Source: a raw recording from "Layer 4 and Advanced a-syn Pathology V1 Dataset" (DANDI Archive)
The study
Alpha-synuclein preformed fibrils, which seed Lewy-like aggregates, were injected into mouse primary visual cortex (V1), and neuronal calcium was imaged there in vivo months later. The file does not say whether this mouse received fibrils or was a control.

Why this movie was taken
It is one of many runs collected to follow layer 4 activity 3-6 months after injection; this one is at 3 months. It is a visual stimulation run labelled DG, read as drifting gratings; stimulus times are not stored. Live Scnn1a-Cre:GCaMP8s mouse, two-photon imaging of one V1 plane. GCaMP8s, mainly in layer 4 excitatory neurons, brightens when they fire and does not label aggregates. Left: fluorescence, fixed contrast. Right: same field as dF/F above each pixel's 30th percentile in this clip, 0% (black) to +92% (white); fine speckle is noise and embossed edges are tissue motion. Excerpt of raw frames 676-1275 of 1500 (10 Hz), 4 averaged per frame: 150 frames, 0.4 s apart, 0-59.6 s. Frames were rigidly aligned (largest shift 5 px) and smoothed; bleaching was not corrected. Scale not recorded; orientation may be rotated or mirrored. The recording was not chosen for its content and may be uneventful.

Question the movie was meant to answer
Which labelled cells in this field change in calcium signal during the visual stimulation run, when, and are the changes shared between cells or separate?

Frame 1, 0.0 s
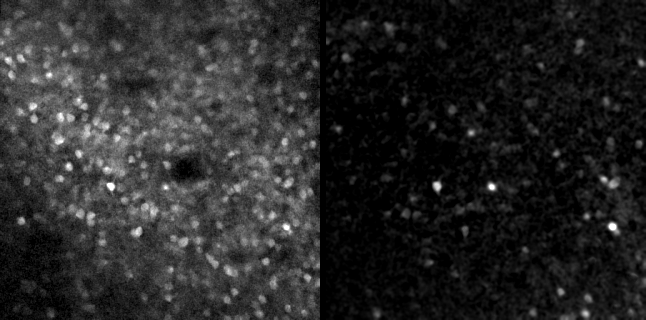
The system is a sheet of mainly layer 4 excitatory neurons in the visual cortex of a living mouse, packed as small round somata in a haze of labelled neurites and out-of-focus cells. The unlabelled gap near the centre is probably a blood vessel crossing the plane. From other work, these neurons receive thalamic visual input and excite one another, while unlabelled inhibitory cells restrain them. Many respond best to particular grating orientations or directions, so each grating should recruit only a subset. Spikes open voltage-gated calcium channels, and GCaMP8s reports the calcium that enters, brightening quickly and fading more slowly as calcium is cleared. The run asks whether cells fire separately or together; alpha-synuclein pathology could alter this, but the mouse's treatment is unknown and aggregates are invisible here.

At the start, activity is sparse. Three somata stand far above their own baselines: one beside the vessel, one further to its left, and one across the field to its right. A scattering of others is weakly raised, and most show no clear rise. Many somata bright in raw fluorescence are dark in dF/F, so their brightness probably reflects indicator level or resting calcium rather than current firing. Whether a grating is on cannot be told, and one frame cannot separate rising from decaying signals.

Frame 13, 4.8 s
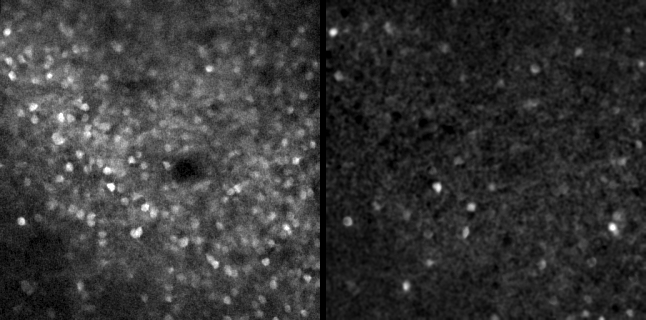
The neurons are firing in separate, staggered bouts. The soma beside the vessel and the one to its left both dip by 1.6 s and recover by 2.4-3.2 s, then part: the left cell stays high while the vessel-side cell fades. The cell across the field decays from its initial peak and brightens again at 4.8 s. With an indicator that fades within a second or so, such sustained or renewed signals probably mean repeated spiking rather than slow clearance of one burst.

Between those first two cells and slightly below, another soma rises by 1.6 s, just as they dip, then fades and brightens again. A cell at the far upper-left edge switches on only by 4.0 s. Different tuning to a grating could produce this mix, as could spontaneous firing.

The haze lifts across the whole field at 0.4-0.8 s and again at 4.4-4.8 s, about 4 s apart. The tissue neither shifts nor loses focus with these lifts, so shared activity of the labelled neuropil is likelier than movement, and a repeating visual stimulus could drive it. The haze adds to every soma, so the late somatic rises are less certain.

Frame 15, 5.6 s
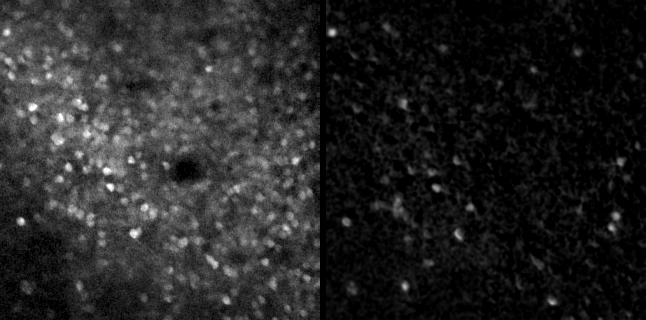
Activity passes between neighbouring neurons rather than rising or falling as one. Across the field from the vessel, the strongly active soma loses much of its signal by 5.6 s, while the soma touching it, only faintly raised at 4.8 s, brightens to match it. Another cell nearby, further up the same side, strengthens by 5.2 s and remains raised. These rises occur while the surrounding haze falls, so they probably reflect new spiking. Adjacent cells with different tuning or inputs could trade off this way, though the movie cannot show which.

The vessel-side soma and the one to its left both fade, consistent with reduced firing and calcium clearance, but part of that drop is shared with the haze. The upper-left edge cell stays on.

The tissue slides sideways by a small fraction of a soma width after the haze has begun to fall, and it keeps its focus, so movement does not explain the preceding field-wide lift; neuropil activity remains the better candidate. The slide can still emboss edges, so several patches newly bright at 5.6 s, especially among the crowded cells left of the vessel, may be displaced somata rather than recruited ones.

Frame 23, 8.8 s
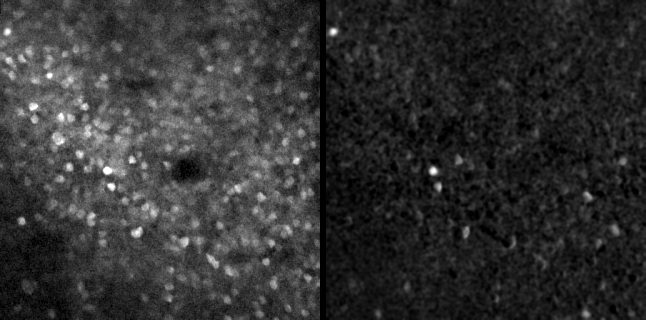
Two neighbouring neurons left of the vessel now fire together while most of the field stays quiet. They are the cell that faded at 5.6 s and one just above it. By 6.0 s the upper soma jumps from weak to strong and the lower one recovers. Both stay high at 6.8-7.6 s although the haze darkens, so the signal is probably their own repeated spiking. They then part: the upper cell is brighter again by 8.4 s, while the lower fades by 8.8 s even as the haze lifts. Shared tuning or input could start both, with adaptation or inhibition differing later, but their overlap may be chance.

The touching pair across the field fades together by 7.2 s, so their earlier trade-off was brief. The upper-left edge cell remains active. A soma below and left of the pair brightens by 7.2 s and fades by 8.8 s, while another near the lower-right edge peaks around 8.4 s.

The haze lift at 8.8 s is the third, again about 4 s after the last. Most other runs of this kind, including ones from other mice, show a similar rhythm, so it probably follows the stimulus cycle. In V1 layer 2/3, neuropil responds to gratings more reliably than neighbouring somata [PMC5519560]. Embossed edges still make the latest weak patches uncertain.

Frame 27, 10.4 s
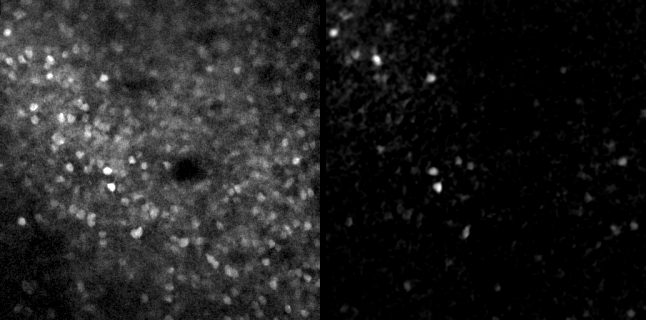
Two more neurons join in the upper-left part of the field, one after the other. The soma nearer the vessel switches on at 9.6 s and is slightly dimmer by 10.4 s. The one closer to the still-active edge cell is weak at 9.6 s, then strong at 10.0-10.4 s. Their fast onsets fit new spike bursts, and a shared grating drive with different latencies is possible, but so is coincidence.

In the pair left of the vessel, the balance reverses. The lower cell, which had faded at 8.8 s, brightens again from 9.6 s, while the upper one fades by 10.4 s. Both seem to fire in repeated bouts with offset timing. Toward the right edge, one soma strengthens by 9.6 s as a lower neighbour declines.

The surrounding haze collapses from 10.0 s but persists around the newly active upper-left cells. The field keeps its focus here, so this is probably local neuropil active along with those cells, although a slight tilt cannot be excluded. The new somatic rises oppose the wider drop, so they are probably real firing.

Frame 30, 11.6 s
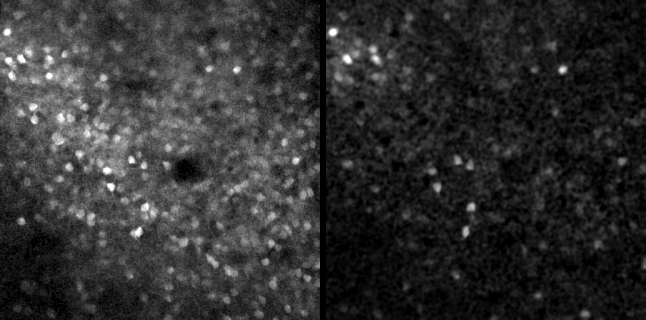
Activity is spreading among neighbouring neurons in the upper-left cluster while other cells switch on far away. Between the still-active edge cell and the soma that fired at 10.0 s, another soma jumps from near baseline to strong by 10.8 s and stays high. A third, touching the earlier soma, brightens more gradually through 11.2 s. The earlier soma weakens but remains active, so their bouts overlap without sharing an onset. Shared input or tuning could recruit such a cluster, as could local excitation, but the movie cannot separate these.

This is not purely local: a soma in the upper right climbs steadily from 10.8 to 11.6 s, and two below the pair left of the vessel strengthen, the lower one first. The pair itself dims, and the upper-left cell nearer the vessel almost fades out. These declines run against a field-wide rise in haze, so they probably reflect reduced spiking and calcium clearance. The weaker rises in two somata just left of the vessel may partly be that haze, whether from neuropil activity or axial movement.

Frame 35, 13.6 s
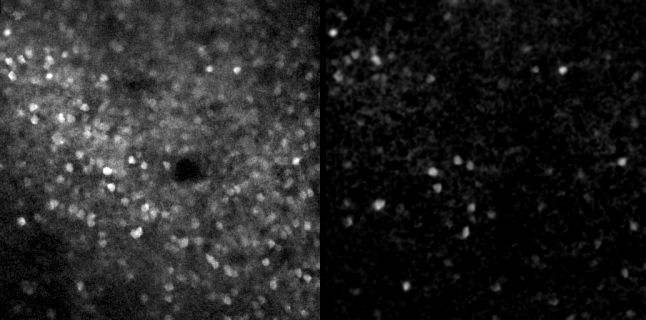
Three neurons in the previously quiet lower-left part of the field now join almost together, while the upper-left cluster quiets. Two are weakly raised at 12.8 s; all three stand out by 13.2 s and persist at 13.6 s, though one stays much weaker. Their near-shared onset suggests common drive, perhaps from a grating, more than the earlier staggered bouts did. It comes as the field-wide haze passes its peak at 12.4-12.8 s, the next lift in its roughly 4 s rhythm. Their strong signals survive the haze collapse that follows, so spiking is likelier than a share of that glow.

In the upper-left cluster, the neuron that jumped on at 10.8 s fades sharply by 13.2 s and is weak at 13.6 s, whereas a neighbour and the edge cell remain active. Near the lower right, one soma peaks around 12.0 s and fades by 12.8 s. A right-edge soma and the upper cell of the pair left of the vessel instead strengthen by 13.6 s. Opposite changes across the field again fit separate, overlapping bouts better than one population-wide response.

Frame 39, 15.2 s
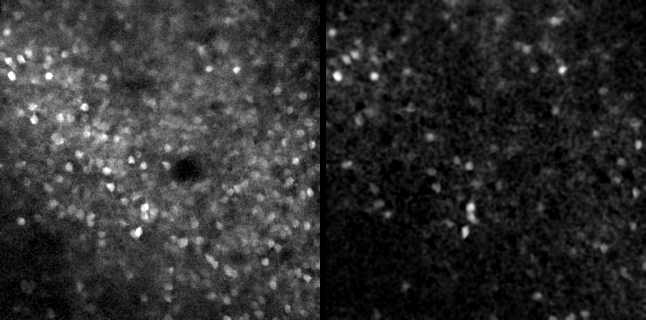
Firing moves to new neurons in the upper-left cluster while the lower-left trio drops out. A soma at the cluster's left edge jumps from weak to strong by 14.0 s, as the haze falls, so it probably fired a spike burst. A second, deeper in the cluster, switches on by 14.4 s. Both remain strong at 15.2 s, while a neighbour just above the second fades, another staggered handover.

The trio shared an onset but not an ending: its strongest cell drops steeply by 14.0 s, while the lowest fades gradually through 15.2 s. This weakens the case for one common drive, though different adaptation or inhibition could end a shared response at different times.

Below the pair left of the vessel, one soma strengthens from 14.0 s and another stays active as the pair fades. The upper-right soma barely changes, probably from sustained spiking. Fainter new somata toward the right appear with a field-wide haze rise from 14.4 s that falls between the regular 4 s lifts. The tissue does not lose focus, so shared neuropil glow is a likelier contributor there than movement.

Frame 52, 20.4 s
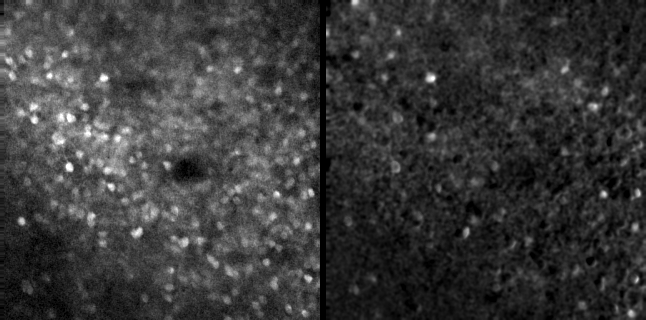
Firing keeps changing hands, and few neurons hold it for long. In the upper-left cluster, the left-edge soma and the deeper one that switched on around 14 s weaken by 16.8 s and lose most of their signal by 17.6 s. The two active somata below the pair left of the vessel also decline from 16.8 s. A lone lower-left neuron then peaks at 17.2-18.0 s and fades over the next two seconds. The pair itself strengthens through 18.4 s, another overlapping bout; the upper cell then fades while the lower holds until 19.6 s.

The upper-right soma stays active until 19.6 s, probably by repeated spiking. One neighbour is active briefly around 16 s, and another jumps on at 18.0 s and fades gradually through 20.0 s. At the right edge, two further somata fire in succession, one strongest at 16.0 s and a lower one at 19.2-19.6 s.

At 20.4 s a neuron on the vessel-facing side of the upper-left cluster, apparently the one that fired at 9.6 s, jumps from weak to strong, in raw fluorescence too, so it probably fired a burst. The haze rise falls on the regular 4 s rhythm, but the ring-like outlines toward the right look like tissue displacement rather than recruitment.

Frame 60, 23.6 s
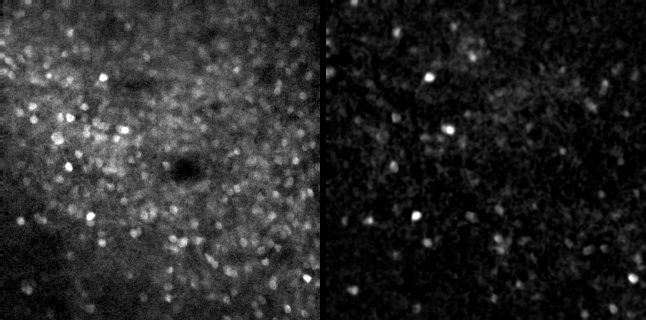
Several widely separated neurons now light up in overlapping, sustained bouts. The upper-left neuron that switched on at 20.4 s stays strong throughout. A soma between it and the vessel is weak at 20.8 s, strong by 21.6 s and still bright at 23.6 s. Its smaller neighbour starts alongside it but peaks around 22.4 s and is nearly gone by 23.6 s, so a similar onset again does not mean a similar duration. A lower-left neuron jumps on at 22.0 s, and one at the lower-right edge strengthens over 21.2-22.4 s; both persist. Near the bottom edge, one cell peaks at 21.6 s and another around 22.4 s, both then fading.

The clustering of onsets within about two seconds would fit a grating recruiting similarly tuned cells, but chance overlap or a change in arousal could also produce it. So could movement: from 20.8 s the imaged plane itself changes slightly and stays displaced through 23.6 s, leaving dark pits where some somata have left focus. Persistence after the haze collapses therefore does not rule out refocusing. The strongest few cells are probably spiking, since they change at different times under one displacement, but the raised number of active cells is not firm evidence of wider recruitment.

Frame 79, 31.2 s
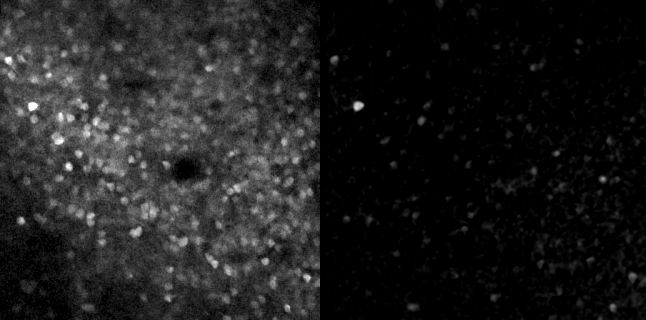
The sustained bouts end one neuron at a time, leaving the population much quieter by 31.2 s. The neuron nearest the vessel and the lower-left one decline steadily and have lost about half their signal by 25.2 s. The upper-left neuron fades from 26.0 s. The lower-right one dips by half at 24.0-24.4 s, recovers by 25.2 s and weakens from 26.4 s, so it probably fired two bouts. Such staggered endings, while the plane is still displaced, argue for separate firing and against one stimulus offset ending all four together, although tuning and adaptation could stagger them.

A few others take over. A soma on the left is strong from 24.8 to 27.2 s, one above and right of the vessel stands out over the same period, and one near the bottom edge at 27.2 s. A right-side neuron switches on at 28.0 s, holds until about 30.4 s and then fades; this outlasts the uneven haze lift around 28.8 s, so it is probably repeated spiking. The plane returns gradually to its earlier view by about 30 s.

Near the left edge, a neuron climbs from weak at 30.0 s to strong at 31.2 s, in raw fluorescence too, while most somata stay dim. This is probably its own spike burst, without wider recruitment.

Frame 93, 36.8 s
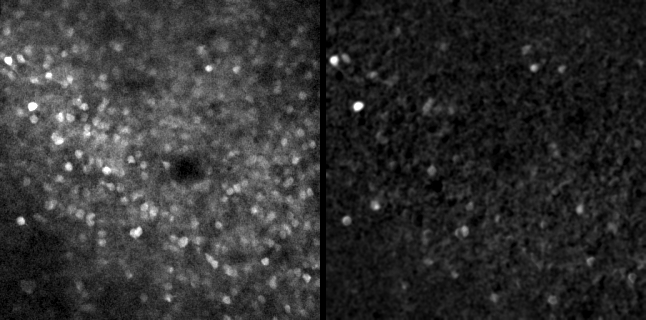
Three widely separated neurons join the still-firing left-side neuron almost together, then part. A soma at the upper-left edge, below the edge cell active earlier, starts by 32.4 s; an upper-right soma and a lower-left soma follow by 32.8 s, and all three are strong by 33.2 s. They persist at 34.0 s as the haze falls, so spiking is likelier than refocusing. By 34.8 s the upper-right and lower-left cells have dimmed, but the new edge cell stays strong. Their start falls on a field-wide haze lift at 32.4-32.8 s, still in its 4 s rhythm, so a common drive such as a grating could start them together, with tuning or adaptation ending them separately; chance overlap remains possible.

The left-side neuron stays strong throughout, far longer than indicator decay alone would allow, so it probably keeps spiking while most neighbours stay quiet. By 36.0 s, a soma left of the vessel and another below it are active, and the upper-right cell has partly recovered. At 36.8 s one of its neighbours and another lower-left soma brighten in raw fluorescence too, but they do so with the next haze lift, so shared neuropil glow may contribute to the weaker rises.

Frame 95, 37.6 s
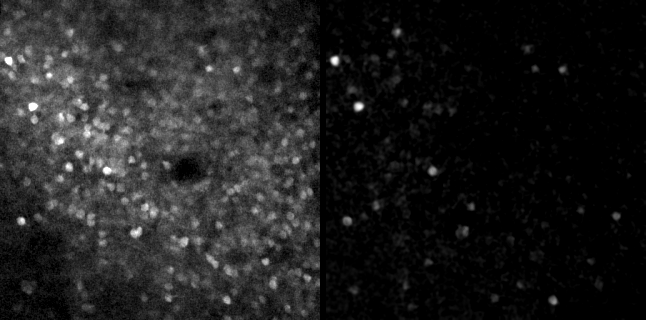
Activity changes hands again in several places as the haze collapses, so these rises probably reflect spiking rather than refocusing. In the upper right, the soma that had partly recovered dims by 37.2 s while its close neighbour strengthens and stays on at 37.6 s, another trade-off between nearby cells. The soma left of the vessel climbs from weak to clearly active. A neuron near the top of the upper-left region and one near the right edge both stand out first at 37.2 s and persist, and a bottom-edge soma brightens over the same interval. These near-shared onsets in distant cells come just after the regular haze lift at 36.8 s, so they could follow a grating, but they are modest and could coincide by chance.

Of the two lower-left somata, the one nearer the vessel largely fades while the other persists. A right-side soma raised at 36.8 s also fades with the haze, so shared neuropil glow may have contributed to its brief rise. The edge cell and left-side neuron remain strongest, probably still spiking.

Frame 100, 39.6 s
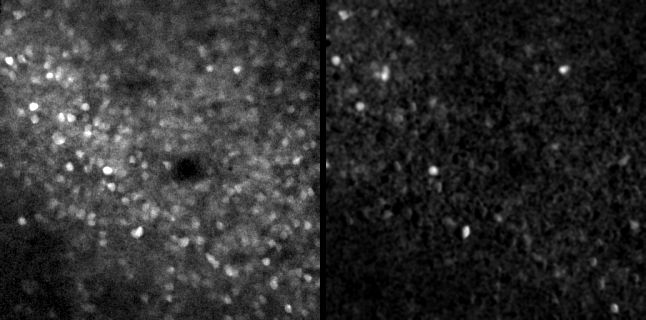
Firing renews in a different set of neurons after most of the modest 37.2 s group drops out. The right-edge and bottom-edge cells fade sharply by 38.0 s and the one near the top is weak by 38.8 s, so their near-shared bout was brief. The lower-left soma also declines. In the upper right, the neighbour that took over at 37.2 s dims at 38.0 s, then climbs strongly through 39.2-39.6 s. A soma in the upper-left cluster switches on over the same interval, while one below and left of the vessel, already rising at 38.8 s, intensifies. The neuron left of the vessel, active throughout, surges at 39.6 s.

Shared visual drive could raise these distant cells together, but haze and embossed edges rise too, so movement may enhance the weaker or elongated signals. The edge cell and left-side neuron dim against that lift, by 38.8 s and 39.6 s respectively, probably as spiking slows and calcium clears.

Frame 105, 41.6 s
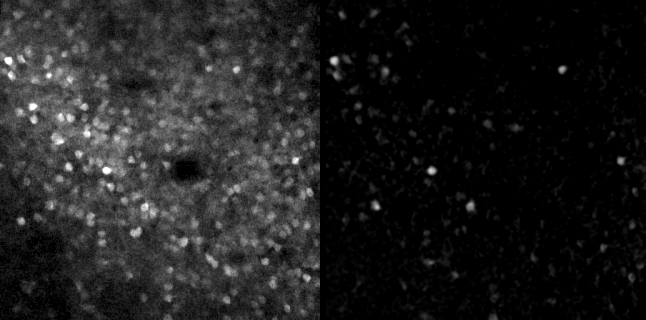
The neurons that surged around 39.6 s wind down at different rates while new ones take over. The soma left of the vessel peaks at 40.0-40.8 s and is still strong at 41.6 s, and the upper-right soma dims only gradually, so both probably keep spiking at a falling rate. The upper-left cluster soma fades steadily after 40.0 s. The one below and left of the vessel declines faster and is nearly gone by 41.6 s. The left-side neuron's long bout ends as it sinks to a weak signal, but the edge cell stays strong, so its earlier dimming was only a lull.

A right-edge soma climbs from 40.4 s to clearly active at 41.6 s. Two somata in the lower-left region jump on together at 41.6 s, against a haze collapse, which makes new spike bursts more likely than refocusing. One sits just above the faded cell, another handover between neighbours. Shared visual drive could start these two together, but one frame cannot show whether they will persist.

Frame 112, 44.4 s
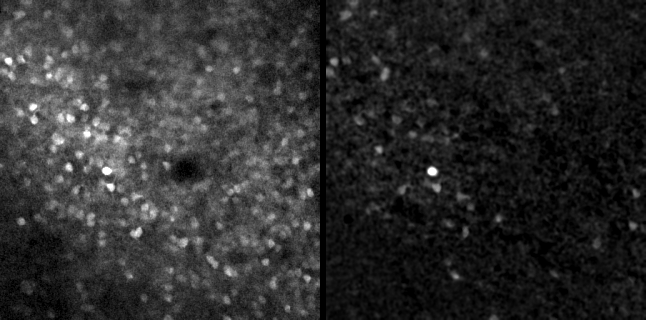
Firing concentrates in a few neurons left of the vessel while more distant cells drop out. The strong soma there dims through 42.0-42.4 s, then surges by 43.2 s to the brightest signal in the field and holds it through 44.4 s. Its wind-down was therefore only a lull, and renewed, sustained spiking is likely. The soma just below it, probably its partner in the earlier pair, rises from 42.4 s, peaks around 43.2-43.6 s and weakens, again sharing a bout but not its length. Two neurons farther up and left jump on together at 42.4 s and fade gradually, the one nearer the vessel more completely. Shared visual drive or local excitation could link these onsets.

The two lower-left somata that started together at 41.6 s end separately, the farther one first. The upper-right and right-edge cells fade mostly by 43.2 s, and the edge cell declines by 44.4 s. Tissue drift from 43.2 s and the haze lift at 44.4 s make weaker rises uncertain, but cannot readily explain these opposite changes.

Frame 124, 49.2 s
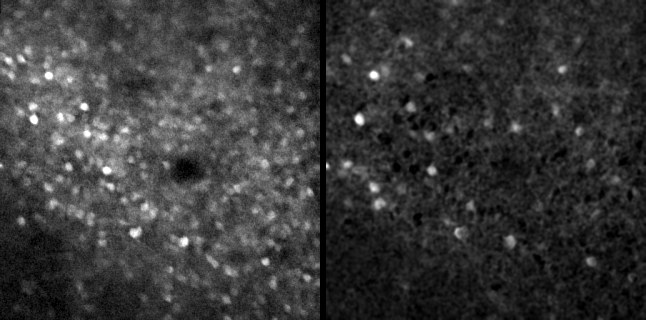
Sustained firing left of the vessel now shifts toward the upper-left neurons. Two somata there brighten together by 45.2 s as the haze collapses, so new spiking is likelier than refocusing. The one farther from the vessel builds through 48.4 s and stays strong, while its partner holds until 47.6-48.8 s and then dims: again a similar onset with different durations. Shared drive could start them, with adaptation or inhibition ending one sooner.

The dominant soma left of the vessel keeps a strong signal through 48.8 s, probably by repeated spiking, then falls by 49.2 s along with its weaker lower partner. A soma below them is on from 46.0 to 48.4 s, and a left-side soma peaks at 48.4 s.

Another upper-left neuron climbs from 48.0 s and is strong by 49.2 s, in raw fluorescence too, probably from building spike activity rather than one sudden burst. Distant cells also brighten at 49.2 s, one below the vessel clearly so in raw fluorescence. The lifted haze falls on its regular 4 s rhythm, while dark pits beside somata signal some displacement, so the weaker rises are not firm evidence of a shared response.

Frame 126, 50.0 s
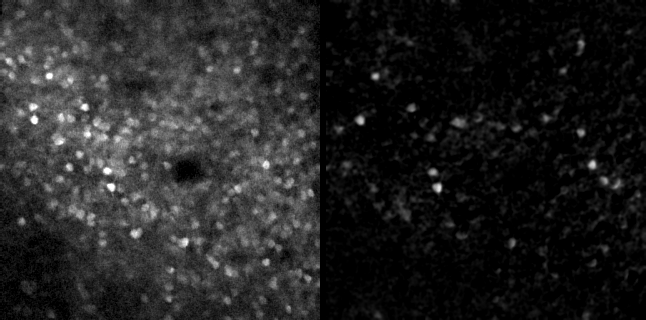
The lower neuron of the pair left of the vessel fires again just as most of the field falls quiet. Nearly silent at 49.2 s, it is weak at 49.6 s and by 50.0 s outshines its upper partner, which holds a moderate signal. Raw fluorescence rises too while the haze collapses, so a new spike burst is likelier than refocusing, and this time the lower cell starts without a matching surge above it. That weakens the idea of one fixed common drive to the pair.

Toward the right edge, another neuron strengthens through 49.6-50.0 s, with two neighbours below it brightening. This overlap, just after a regular haze lift, could reflect shared visual drive or chance. A broader patch above and left of the vessel also rises, perhaps a soma with active neuropil, though uneven movement is possible.

The two strongest upper-left neurons fade gradually, consistent with slowing spikes and calcium clearance. The cells below the vessel and in the lower left mostly sink with the haze, so their 49.2 s rises probably included shared neuropil glow or displacement.

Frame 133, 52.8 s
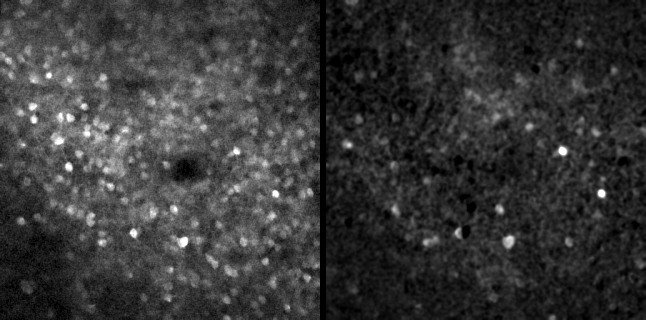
Two right-side neurons burst into strong firing together, the clearest shared onset in some time. Both are near baseline at 50.8 s and by 51.2 s saturate the dF/F display, rising in raw fluorescence too. They remain saturated through 52.8 s while the haze dips and returns, so refocusing is unlikely and repeated spiking is probable, though saturation hides any change in rate. A grating onset preferred by both would explain this, as would shared local input or chance.

Their onset overlaps the end of the neighbouring right-edge bout: the neuron already active there and the one below it strengthen through 50.8 s, then fade by 52.0 s. The lower neuron of the pair left of the vessel also drops sharply at 51.2 s and is almost gone by 52.0 s.

Two somata below the vessel strengthen from 52.4 to 52.8 s and a left-edge neuron is on, probably firing. Dark pits beside a brightened lower-left soma, with the renewed haze lift, make movement a likely contributor to other late rises.

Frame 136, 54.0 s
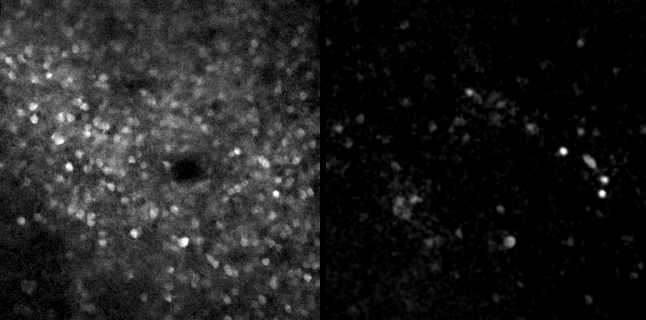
Firing returns to two neighbours of the strongly active right-side neurons. By 53.6 s a soma just above the lower of the pair switches on, as does an elongated signal between the two, perhaps two overlapping somata. Both strengthen by 54.0 s, in raw fluorescence too, while the haze collapses, so new spiking is much likelier than refocusing. These are the same right-edge neurons that were active at 49.6-50.8 s and faded as the pair took over, so this is a second bout rather than spread to fresh cells. The original pair stays strong, probably through continued spiking. One stimulus onset cannot explain this order; alternating drive from changing stimuli, local competition or chance could.

Above and left of the vessel, another neuron jumps on at 53.2 s and then fades steadily, a brief burst. A diffuse patch below and left of the vessel brightens at 53.6 s and outlasts the haze, possibly local neuropil with a few somata.

The two somata below the vessel decline, the larger more slowly. The lower-left soma fades as its adjacent dark pit disappears, supporting movement as the cause of its earlier brightening.

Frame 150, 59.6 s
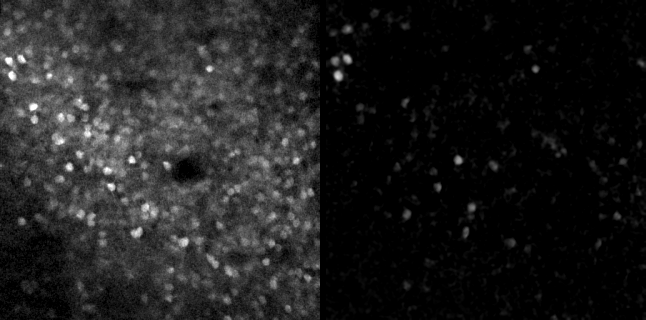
The right-side group falls quiet, and a tight cluster at the upper-left edge fires as the clip ends. The lower of the two strong right-side neurons dims first, by 54.8 s, and its partner and the two neighbours that had fired again are all weak by 56.0 s. This drop, more closely timed than many earlier endings, would fit loss of a shared drive, though adaptation or inhibition could also cause it. The soma above the lower neuron and the elongated signal partly recover by 57.6 s and then fade; the regular haze lift around 56.8 s makes renewed spiking uncertain.

Three adjacent edge somata stand out by 58.8 s, two of them strongly, and remain so at 59.6 s, in raw fluorescence too and without a haze lift, so near-shared spiking is likely. All three were active earlier in the clip, but in separate bouts. Similar tuning or local excitation could explain their overlap now. A soma just left of the vessel, nearer it than the earlier dominant cell, is active from 56.0 s, while a lower-right neuron, strong at 58.8 s, is already fading.

Overall, small groups sometimes share onsets, but most bouts remain separate. The haze repeats about every 4 s, probably with the stimulus cycle, yet without stimulus times no bout can be assigned to a grating.

